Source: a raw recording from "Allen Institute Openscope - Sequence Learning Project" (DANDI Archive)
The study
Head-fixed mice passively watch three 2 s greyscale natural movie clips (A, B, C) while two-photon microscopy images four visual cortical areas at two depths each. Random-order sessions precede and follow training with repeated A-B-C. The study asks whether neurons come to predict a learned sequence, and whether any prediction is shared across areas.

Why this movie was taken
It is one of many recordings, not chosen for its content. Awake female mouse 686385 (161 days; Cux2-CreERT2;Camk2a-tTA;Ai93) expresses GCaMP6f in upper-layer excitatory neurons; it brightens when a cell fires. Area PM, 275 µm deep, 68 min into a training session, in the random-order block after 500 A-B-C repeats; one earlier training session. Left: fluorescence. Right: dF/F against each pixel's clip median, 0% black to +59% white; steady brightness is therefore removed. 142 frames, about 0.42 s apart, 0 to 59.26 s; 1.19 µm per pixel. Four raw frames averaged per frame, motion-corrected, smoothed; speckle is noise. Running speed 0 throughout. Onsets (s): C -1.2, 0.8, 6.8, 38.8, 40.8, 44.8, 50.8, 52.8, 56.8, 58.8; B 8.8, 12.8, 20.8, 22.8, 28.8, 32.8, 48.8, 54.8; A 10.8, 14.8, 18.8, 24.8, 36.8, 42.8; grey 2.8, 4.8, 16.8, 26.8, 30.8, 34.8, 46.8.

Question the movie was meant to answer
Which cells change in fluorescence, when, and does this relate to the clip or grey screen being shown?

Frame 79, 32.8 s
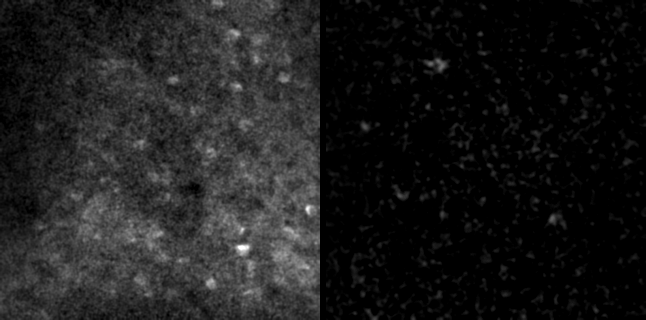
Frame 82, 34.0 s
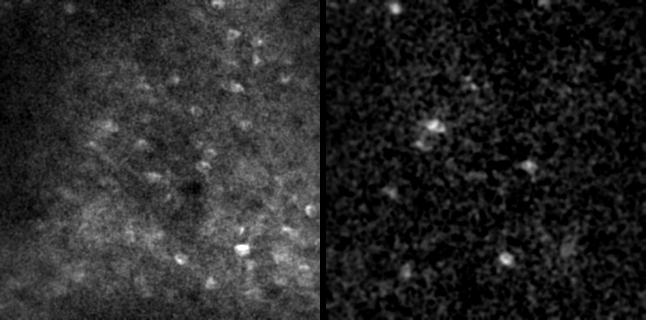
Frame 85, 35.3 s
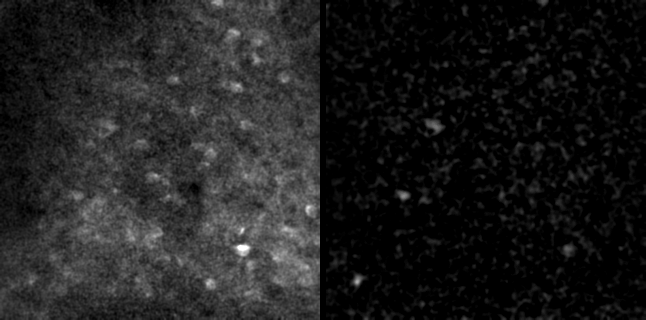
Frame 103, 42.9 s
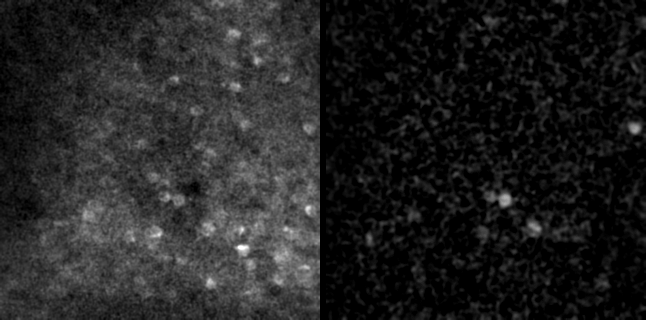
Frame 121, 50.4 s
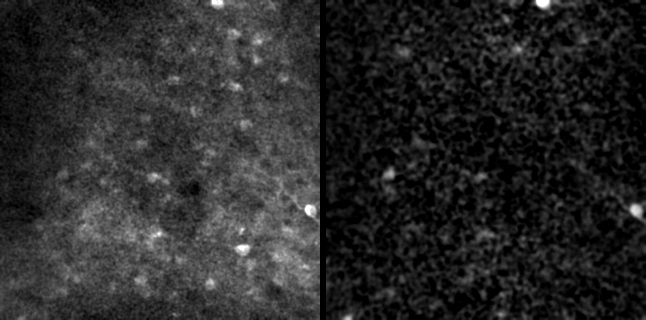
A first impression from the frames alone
One neuron rises late in grey periods, close to when the next clip is due. Seen: the same site is raised at 28.6 s (1.8 s into grey), very faintly at 32.8 s as grey ends, strongly at 37.0 s (0.2 s after grey ends), and again at 48.3-48.8 s. Thus each of the last four greys has some late signal here, two weak. In the third of these it was already raised 0.5 s into grey and grew. The screen is constant at these times, so no new image explains the rise. Inference: it could be a slow offset response, a timing or expectation signal for the next 2 s item, or spontaneous firing. The first three greys show no clear event at this site in the sampled frames, and two events are near noise.

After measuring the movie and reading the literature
A visual neuron more active during grey screens
In one minute of random-order viewing, a neuron in a mouse's higher visual cortex brightened in all six blank-screen blocks (once only weakly) and hardly during movie clips, but a site matched to it also fired in a recording with no blanks, and six blocks are too few to show that it anticipates the next clip.

First, what could not be done or went against me. The question needs many single, double and long greys; this excerpt has six blocks. Pupil data were not available. And in the grey-free A-B-C movie from three days earlier, the matched site fired in 8 episodes above 3 MAD in 59 s, against 6 here. So grey-only firing cannot be claimed for this cell.

What is seen: a soma-sized spot at panel (77, 195) brightens in 6 of 6 grey blocks, 5 of them above 3 MAD, and in none of the clips beyond a tail of 0.7 s after grey. By mean signal, 6 of 7 grey items rank among the top 7 of 30. Choosing it from 216 sites does not explain this: AUC 0.93 against a shuffled maximum of 0.76. Frames above 3 MAD fall in grey in 9 to 13 of 14 cases, depending on assumed lag.

The claimed 'late' timing is only partly right. The 30.8 s grey had its main event at +0.3 to +0.7 s, and the still quoted, 32.8 s, is a smaller second bump. Late exceeds early in 5 of 7 items, p = 0.22. Yet 4 of 6 peaks lie within 0.5 s of grey end, and the spread is smaller from the end (0.52 s) than from the onset (0.78 s), mainly because the double grey responded about 3 s after onset. A neighbour fires then too; unmixing leaves 4.1 MAD.

Grey-preferring sites are few: 6-7 of 216 here, 2 of 240 and 4 of 233 in two other PM movies, the last untrained, and 0 of 274 (AM) and 0 of 249 (LM, two greys). The same method finds clip-preferring sites, so grey is not unusual.

Best account, inferred: a stimulus-inhibited excitatory cell that recovers on a blank screen with variable delay (about 65%). The mechanism is untested. Processing limits this: dF/F uses a median that is mostly clip time, so inhibition by clips cannot be told from excitation by grey; four-frame averaging blurs timing by 0.42 s; and the 59 s excerpt could by chance favour grey. None of these makes the local soma-shaped events, which also appear in the fluorescence panel.

Nearest opened paper: PMC13496207, stimulus-inhibited ramp-up PM cells in passive mice, seen in naive animals and attributed to relaxation. PMC12094227 describes STIM-OFF clusters. The record does not report this cell, and no project paper was found. What remains is one more example of a known class; expectation is neither shown nor fully excluded.

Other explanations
1. Expectation of the next clip, or elapsed-time signal for a 2 s item (about 8%). For: 4 of 6 peaks within 0.5 s of grey end; SD 0.52 s from end against 0.78 s from onset (the gap depends on the one double grey); late above early in 5 of 7. Against: early main event at 30.8 s; no peak at the first 2 s mark of the double; p = 0.22; order was random. A slow ramp also gives late bias.
2. Sparse or state-dependent firing not specific to grey, coinciding with greys in this minute (about 15%). For: 8 episodes in the grey-free movie. Against: AUC above 0.76, the shuffled maximum over 216 sites.
3. Fast offset response to clip end (about 5%). Against: first rise +0.3 to +1.1 s in four singles (+0.08 s at 34.8 s, on the tail of a B-time signal) and +2.66 s in the double.
4. Pupil, eye or arousal change in greys (about 6%). Running was 0; pupil not available, so untested.
5. Motion, light leak or neighbour spill (about 1%). Motion at most 0.41 px; surround near 0% at most events, up to +4% at 5.9 s; unmixed signal stays.

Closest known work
Nearest: PMC13496207 (opened, passages). Passive awake mice, two-photon imaging of layer 2/3 excitatory cells in PM and PPC; 0.2 s gratings with tone separated by grey. Stimulus-inhibited cells (17-43% of excitatory VIS cells) ramp up in grey, also in naive mice and at random intervals, for about 4 s; attributed to relaxation, not prediction, possibly with suppressed-by-contrast input. Same: area, cell class, passive viewing, grey-time rise, rival tested. Differs: audiovisual gratings, GCaMP8f, populations.
PMC12094227 (opened, passages). Allen change-detection task, spikes; STIM-OFF clusters active in grey intervals and omissions, one step-like, one ramping; visual cortex shows no response locked to expected onset. Differs: task, flashed images.
PMC10849505 (abstract in search only): V1 layer 2/3 activity at the time of an omitted expected stimulus; the lead for the timing reading.
Left as new: only one example with 2 s natural clips in this dataset.

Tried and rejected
- 'Late only': rejected; early events at 31.1-31.5 and 35.3-35.7 s.
- 'First three greys silent': partly rejected; 5.9 s holds after unmixing, 16.8 s is weak.
- My own first wording, 'almost silent in clips' as a property of the cell: narrowed after the grey-free movie gave 8 episodes. They have no fixed phase, but more fall in B or just after: mean signal B 2.2, C 0.8, A -0.6%.
- My '13 of 14 frames in grey' depended on lag: 9 to 13 of 14.
- Is grey special? With the same method, sites above the shuffled maximum were grey 6, A 1, B 4, C 2 in this movie, and grey 4, A 2, B 6, C 5 in rec_16015614. So the method finds clip-preferring sites too. The grey count here is 7 or 6 depending on the shuffle threshold (0.76; 0.77).
- Early-late over 13 selected sites: late 2.7 against early 1.8, p = 0.005. It agrees with ramping, but calcium decay, slow recovery and lagged selection also give it.

